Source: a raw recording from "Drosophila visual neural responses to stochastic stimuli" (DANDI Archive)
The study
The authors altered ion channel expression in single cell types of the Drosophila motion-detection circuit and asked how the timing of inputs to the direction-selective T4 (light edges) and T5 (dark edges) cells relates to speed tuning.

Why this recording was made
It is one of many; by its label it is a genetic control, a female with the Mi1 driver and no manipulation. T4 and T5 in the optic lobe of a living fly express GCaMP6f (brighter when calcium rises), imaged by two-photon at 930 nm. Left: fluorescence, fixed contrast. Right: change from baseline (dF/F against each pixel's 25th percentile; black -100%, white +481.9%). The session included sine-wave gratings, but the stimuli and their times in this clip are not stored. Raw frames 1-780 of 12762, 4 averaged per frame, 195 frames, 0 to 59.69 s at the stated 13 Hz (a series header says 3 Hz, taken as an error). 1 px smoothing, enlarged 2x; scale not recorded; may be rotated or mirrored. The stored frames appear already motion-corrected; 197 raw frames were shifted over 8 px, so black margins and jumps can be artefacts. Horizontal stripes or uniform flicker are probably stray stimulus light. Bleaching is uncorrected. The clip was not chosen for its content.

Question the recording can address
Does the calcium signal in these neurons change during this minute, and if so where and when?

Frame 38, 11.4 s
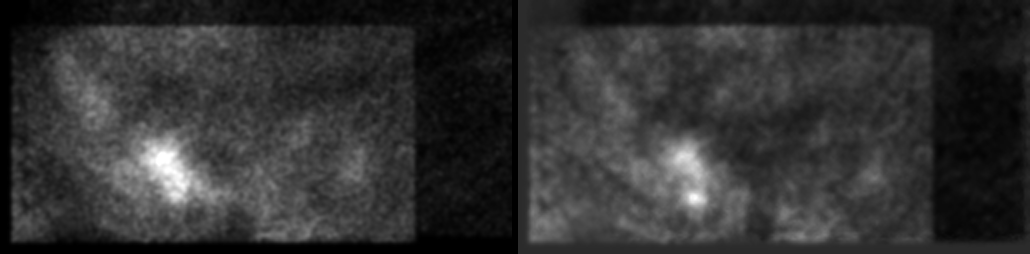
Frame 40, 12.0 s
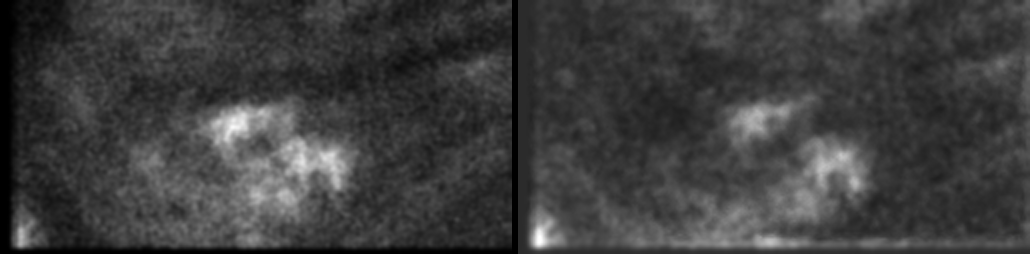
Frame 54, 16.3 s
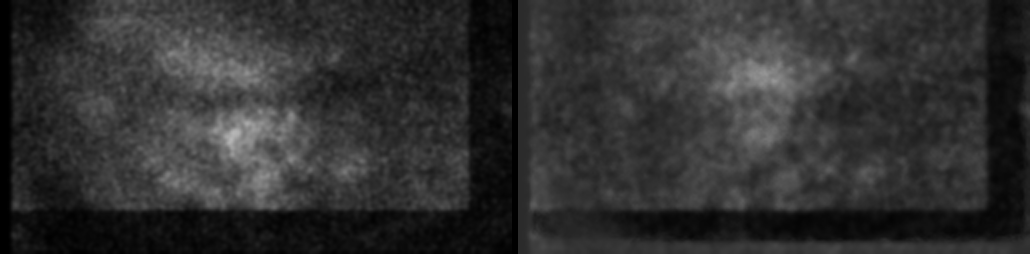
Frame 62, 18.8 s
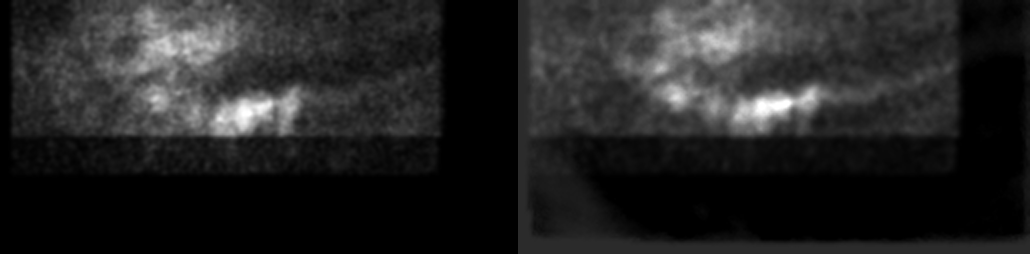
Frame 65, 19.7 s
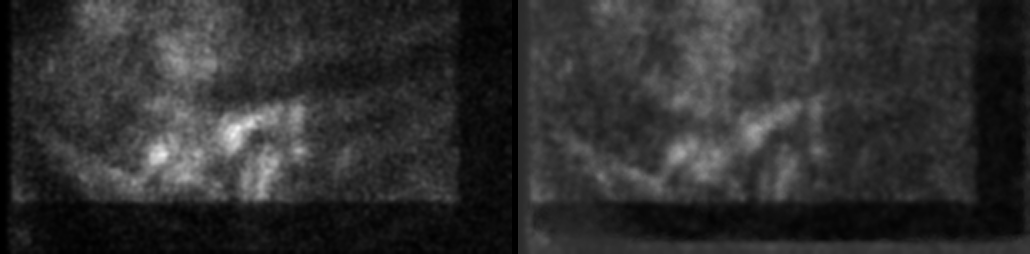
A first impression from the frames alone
A separate corner structure becomes very bright around presumed light-edge passages, with no comparable rise at the visible dark-edge passage. Frames: the corner is raised at 10.2-12.0 s, saturated at 34.2-34.8 s and raised again at 57.8 s. It is nearly dark at 35.7-36.0 s and only faint at 24.0-24.9 s. It is bright in plain fluorescence as well as dF/F, so a near-zero baseline at the field edge is not the whole cause. At 45.5-46.5 s the alignment margin hides it, so the fourth passage is untested. Earlier notes do not explain it. Known: T4 (ON) dendrites lie in the medulla, apart from the T4/T5 terminals in the lobula plate. Inference: the corner could be an ON-driven compartment, such as T4 dendrites or a nearby fibre bundle, entering the field. A second terminal patch or stray light remains possible.

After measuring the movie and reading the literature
Separate corner tissue answers mainly light edges
A strip of tissue beside the main imaged arbor brightens at inferred light-edge passages far more than at dark-edge ones, in this fly where it was visible and in all five other flies opened, as expected if it holds the input branches of the light-edge motion cells.

What cannot be tested comes first. There is no anatomical marker, no T4-only driver and no stimulus log, so the tissue's identity and the polarity of each edge are inferred. The source paper could not be opened.

T4 and T5 axons share the lobula plate, but their dendrites are apart: T4 in the innermost medulla, answering light edges, T5 in the lobula, answering dark ones. A separate piece of tissue answering only light edges would look like T4 dendrites.

The corner rises in 3 of 3 light passages, from about 404 raw units to 773, 1281 and 978. It does not rise in 2 of 2 dark passages where visible. Only the second is a fair test: +5 against +902 for light in the same direction, with the expected time in view from frame 153. In the first, frames 73-76 are lost. The first reader had these two the wrong way round.

Polarity rests on all 6 recordings sharing one schedule, and on a dim background that is higher after two of the sweeps and lower after the other two in 6 of 6, as stray screen light would be.

In the five other flies, a region chosen from brightness alone gives +158 to +588 units to light sweeps. Dark sweeps give -14 to +11 in three flies, +58 and +26 in rec_15982278, and +156 and +44 in rec_15982236. So light dominates in 5 of 5, but silence to dark edges holds in 3 of 5. A band across a dark gap is visible in each. It occurs with Mi1, CT1 and no cell-type driver.

Several measurements go against a clean reading. The dark gap is light-only too, so scatter or stray light contributes, though +223 to +590 remains after subtracting it. One fly, rec_15983261, has slow, plateau-like responses. Travel that reverses with edge direction is clear in only 2 of 5. Most tissue in the other flies leans to light, and the arbor of rec_15983261 barely answers dark edges.

Processing matters but does not create the effect. Black alignment margins hide the corner, lower its baseline and inflate the dF/F panel; averaging four raw frames mixes shifted and unshifted images; smoothing blurs edges; z motion is unmeasured. Plain fluorescence still triples, without tracking residual shift, and the result repeats in steadier flies. One minute gives only five passages.

The best explanation is T4 dendrites entering the field; a T4 fibre bundle is the main rival. T4 dendrites have been imaged in the medulla with T4/T5 lines before and are known to prefer light edges. The finding is real and ordinary.

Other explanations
1. T4 axon or fibre bundle, or other T4-rich tissue at the chiasm. For: band lies at the neuropil edge; travel is clear in only 2 of 5. Against: broad band. No test available separates it. About 0.15.
2. Stray screen light as main cause. For: background rises with light in 6 of 6, and rec_15983261 has plateau-like kinetics. Against: background peaks +24 to +63 outside rec_15982278, whereas band peaks are +158 to +588 in the other flies and brief in the traces of 4 of 5; gap subtraction leaves +223 to +590; travel reverses in 2 of 5. In rec_15982278 the 'background' box (+215, +74, +272, +66) contains responsive tissue and is not a valid control. About 0.03.
3. Scatter or out-of-focus light from the arbor. For: the gap is light-only too. Against: in the main fly the arbor answers dark sweeps (+260, +167) and the corner does not. About 0.03.
4. Movement, including z. For: 197 raw frames were shifted and the fly moves during sweeps. Against: no correlation with margins or residual shift; repeats in rec_15983261, for which no large shifts are noted. Z motion is unmeasured. About 0.03.
5. ON-biased lobula-plate terminals. Against: both horizontal directions drive it; separated by a gap. About 0.05.
6. Lobula T5 dendrites: would be OFF-driven. Under 0.02.
7. GCaMP leak in Mi1: also present with the CT1 driver and with no cell-type driver. Under 0.02.

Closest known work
Nearest opened: PMC5737883 (passages read): two-photon imaging of T4 dendrites in the medulla and T5 dendrites in the lobula at once with one T4/T5 line; mentions 'precisely polarity-specific edge responses observed in T4 and T5'. Same: T4 dendrites as a separate compartment seen with a T4/T5 line. Differs: layer-3 subtype, reverse-phi stimuli.
PMC5582866 (passages read): T4 dendrites in the most proximal medulla, T5 in the lobula; T4 answers brightness increments, T5 decrements. Differs: terminals imaged.
PMC13096777 (passages read): calcium imaging of T4 dendrites; states they respond specifically to moving bright edges. Differs: solitary surviving cells, gratings.
PMC5047565 (search abstract only): terminals as a topographic map.
What is left as new: nothing in biology; only that this compartment enters the field of these recordings.

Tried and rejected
Alignment drift as cause: no correlation.
Stray light as main cause: present in 6 of 6 but small; gap subtraction leaves most of the band response.
Hand-drawn regions as a source of bias: the boxes of checks were drawn after seeing response maps, so a response-blind region was added; same result.
Uniqueness of light preference: rejected; most tiles in the other flies lean to light.
Arbor always answering dark edges: rejected; weak in rec_15983261 (+14, +10).
Frame-by-frame correlation of the main corner with other flies' outer regions (0.32-0.58) against their arbors (-0.14 to 0.51): higher in only 3 of 5, not used as support.
Travel in the main corner: too little tissue in view.
First version of the blind-region script failed on missing values and was rerun.

